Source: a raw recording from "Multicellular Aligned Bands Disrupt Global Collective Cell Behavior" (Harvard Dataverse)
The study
The authors grow primary pig aortic valve interstitial cells on small printed collagen islands on soft gels and study how the cells behave as a group over days in culture. Other experiments in the archive include time-lapses and calcium depletion.

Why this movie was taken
It is one of many untreated islands imaged about daily to record the cell group over culture time. The island is a printed collagen circle, nominally 400 µm across, on a ~20 kPa polyacrylamide gel, in standard medium with 10% serum. Cell type is inferred from the paper. Grey is 10x phase contrast, about 1 µm per pixel (inferred). There are only three frames: culture day 1 (about 24 h after seeding; 0 h), day 2 (27.4 h) and day 3 (50.8 h). The island was relocated and recropped each day, so position, focus and contrast vary, and single cells cannot be followed between frames. Background was evened out; the black margin is outside the camera field. A caspase dye was reportedly added but is not shown. Medium was reportedly changed every 48 h.

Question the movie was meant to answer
Does the arrangement of the cells on the island, or the shape of the group, change between days 1 and 3, and if so, where and how?

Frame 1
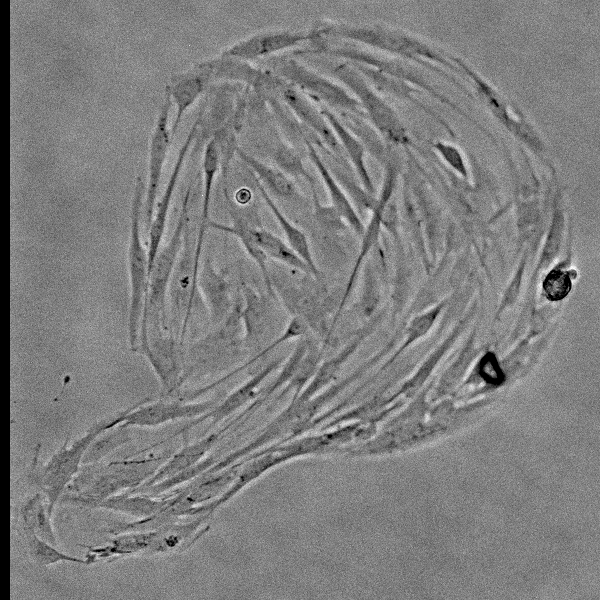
Porcine aortic valve interstitial cells, the fibroblast-like cells that maintain valve matrix, are confined here to a patch of collagen on a soft gel. Such cells grip collagen through integrins, pull with actomyosin, and couple to neighbours through cadherin junctions. The bare gel resists attachment, so the collagen's outline should set the group's boundary. In other confined fibroblast-like layers, spindle cells align with edges and neighbours, while tension accumulates across the group. The daily images test whether this arrangement, or the group's shape, holds or reorganises as the cells pull and multiply.

About a day after seeding, the cells have already attached, spread and elongated into a nearly continuous sheet. Along the curved border, slender cells lie parallel to the edge, forming a thin rim. The interior is less orderly: patches of aligned spindles meet at angles, and some long cells cross their neighbours. The group is not a plain disc: a broad tongue of cells extends from one side, with its cells lined up along its length and continuous with streams in the main body. The tongue probably follows misprinted collagen, though cells bridging or pulling off the pattern cannot be excluded. Contractile force itself is not visible here.

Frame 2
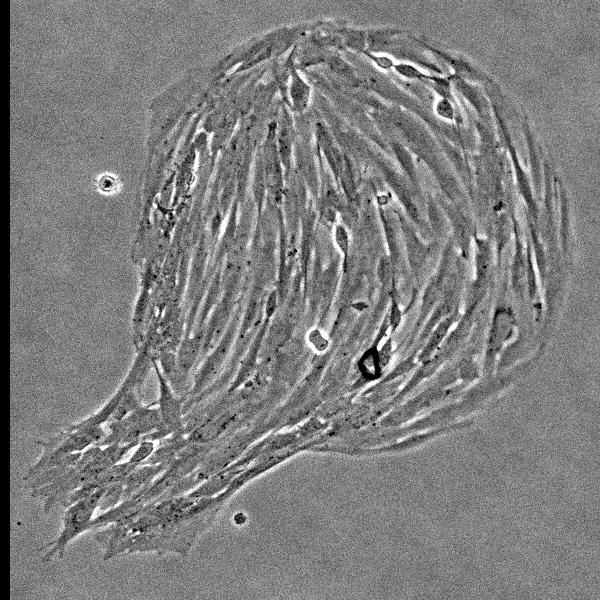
Over about a day the group has gone from patches to a more collective order. A loose fan of spindles already spread from one side of the disc on day 1; its focus now lies about 60 µm farther along the border, and the interior spindles run from it as long, nearly parallel streams that bow along the curved border and turn into the tongue. Most of the earlier crossing cells and angled patches are gone, most clearly on the tongue side of the disc. The cells also look more closely packed, probably through division, although stronger optical contrast on this visit exaggerates the crowding. One rounded, dumbbell-shaped cell could be dividing, though rounding can also mean detachment or death. Crowding and contact guidance between neighbours, plus shared tension, probably spread the alignment inward from the edges.

The whole footprint is largely kept, its area within a few per cent of day 1, and the tongue persists, which fits adhesive collagen beneath it without proving it. Its notched junction with the body has become a smooth concave sweep, and its tip, previously closed by wrapping cells, now ends in points with scalloped edges between them. That suggests contractile edges strung between anchored sites, though force is not measured.

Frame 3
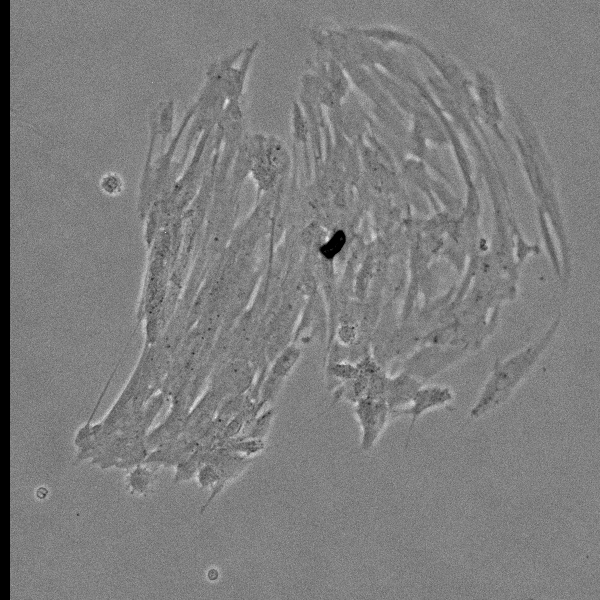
The group is now coming apart: between days 2 and 3 the continuous sheet has become two lobes joined by a central bridge roughly 160 µm wide, and its footprint has shrunk by about a quarter. One cleft has opened at the pole where the streams converged. A larger one has removed the stream that linked the far side of the disc to the tongue, and both expose bare substrate. Cells facing the gaps have concave edges and pointed corners, as expected if actomyosin tension outmatched adhesion to collagen or between neighbours. Such contraction of a valve interstitial cell layer into aggregates is known from other work (PMC10778193). Progressive retraction, sudden tearing, cell death and shear from a medium change remain possible, because the event itself was missed.

The tongue-side lobe keeps its parallel spindles in nearly their day 2 direction, but its tip has retreated by about 90 µm and become blunter. Because cells also left parts of the disc, this retreat does not show whether collagen lay beneath the tongue. In the other lobe, cells still follow the outer rim, while the interior streams have become shorter and less sharply aligned without a clear change in their overall direction. A lone spindle near the former border probably marks where the sheet withdrew. Alignment has therefore not kept the group intact.

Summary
Valve interstitial cells grip collagen through integrins, pull with actomyosin and couple to neighbours through cadherins, so a confined sheet persists only while adhesion withstands tension. That is general knowledge; force and adhesion were not measured here. At 0 h (culture day 1) the cells formed a nearly continuous sheet on a disc with a tongue-like extension. Slender cells followed the edge, while interior patches met at angles around a loose fan. By day 2 (27.4 h by the acquisition record; labelled 25 h), the fan had sharpened into long streams that spread from one pole and curved into the tongue. The sheet looked more crowded, partly because that frame has more contrast. Proliferation and contact guidance probably contributed. By day 3 (about 51 h) the sheet had split into two lobes joined by a central bridge, its footprint had shrunk by about a quarter, and the tongue had shortened by about 90 µm. Concave, pointed edges fit contractile cells pulling between remaining anchors. Tension probably overcame adhesion, but death, a medium change or loss of collagen could also have opened the gaps.

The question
Yes, both change, in sequence. Between 0 h and day 2, the interior aligned into streams while the footprint held to within a few per cent and the tongue's junction and tip were remodelled. Between day 2 and day 3, the outline failed: one cleft opened at the pole of convergence, and a larger gap removed the stream linking the far side of the disc to the tongue. The tongue-side lobe stayed aligned; the other kept edge-following cells, but its interior became less sharply aligned. The movie answers what changed and where clearly, using all three frames. It answers how only partly, because daily sampling missed the rupture. The tongue is not required for such failure: two untreated sister islands without one also had gaps by day 3, a third had deep notches by day 4, and one had rounded into a compact clump by day 4. A handful of islands still cannot establish how typical this is.

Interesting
First, the clefts lie where streams converged and where they bent into the tongue, so cell arrangement may set weak points. On the sister island of the same sample, the border also failed by day 3 near both poles where streams had converged on day 2. The polar cleft here runs roughly along the cells, suggesting lateral separation; the larger gap interrupts a stream. The locations are clear, the link tentative. Traction and monolayer stress maps with hourly imaging across many islands could test it.

Second, order survived in the tongue-side lobe and along the other lobe's rim but weakened in that lobe's interior. Tension between opposite anchors may maintain alignment, and its release may permit disorder. Confidence is low. Laser-cutting a stream, or mild myosin inhibition on day 2, would test this.

Third, the day 3 gaps contain almost no cells, and some granular cells with ruffled or spiky margins sit beside them or at the tongue tip. The gaps may be recent, or collagen may have left with the cells; the granular cells may be respreading, retracting or dying. Gaps at the same visit on two other islands could mean a common maturation time or a shared disturbance such as a medium change. Confidence is low. Fluorescent collagen, the caspase channel and continued imaging could distinguish these.

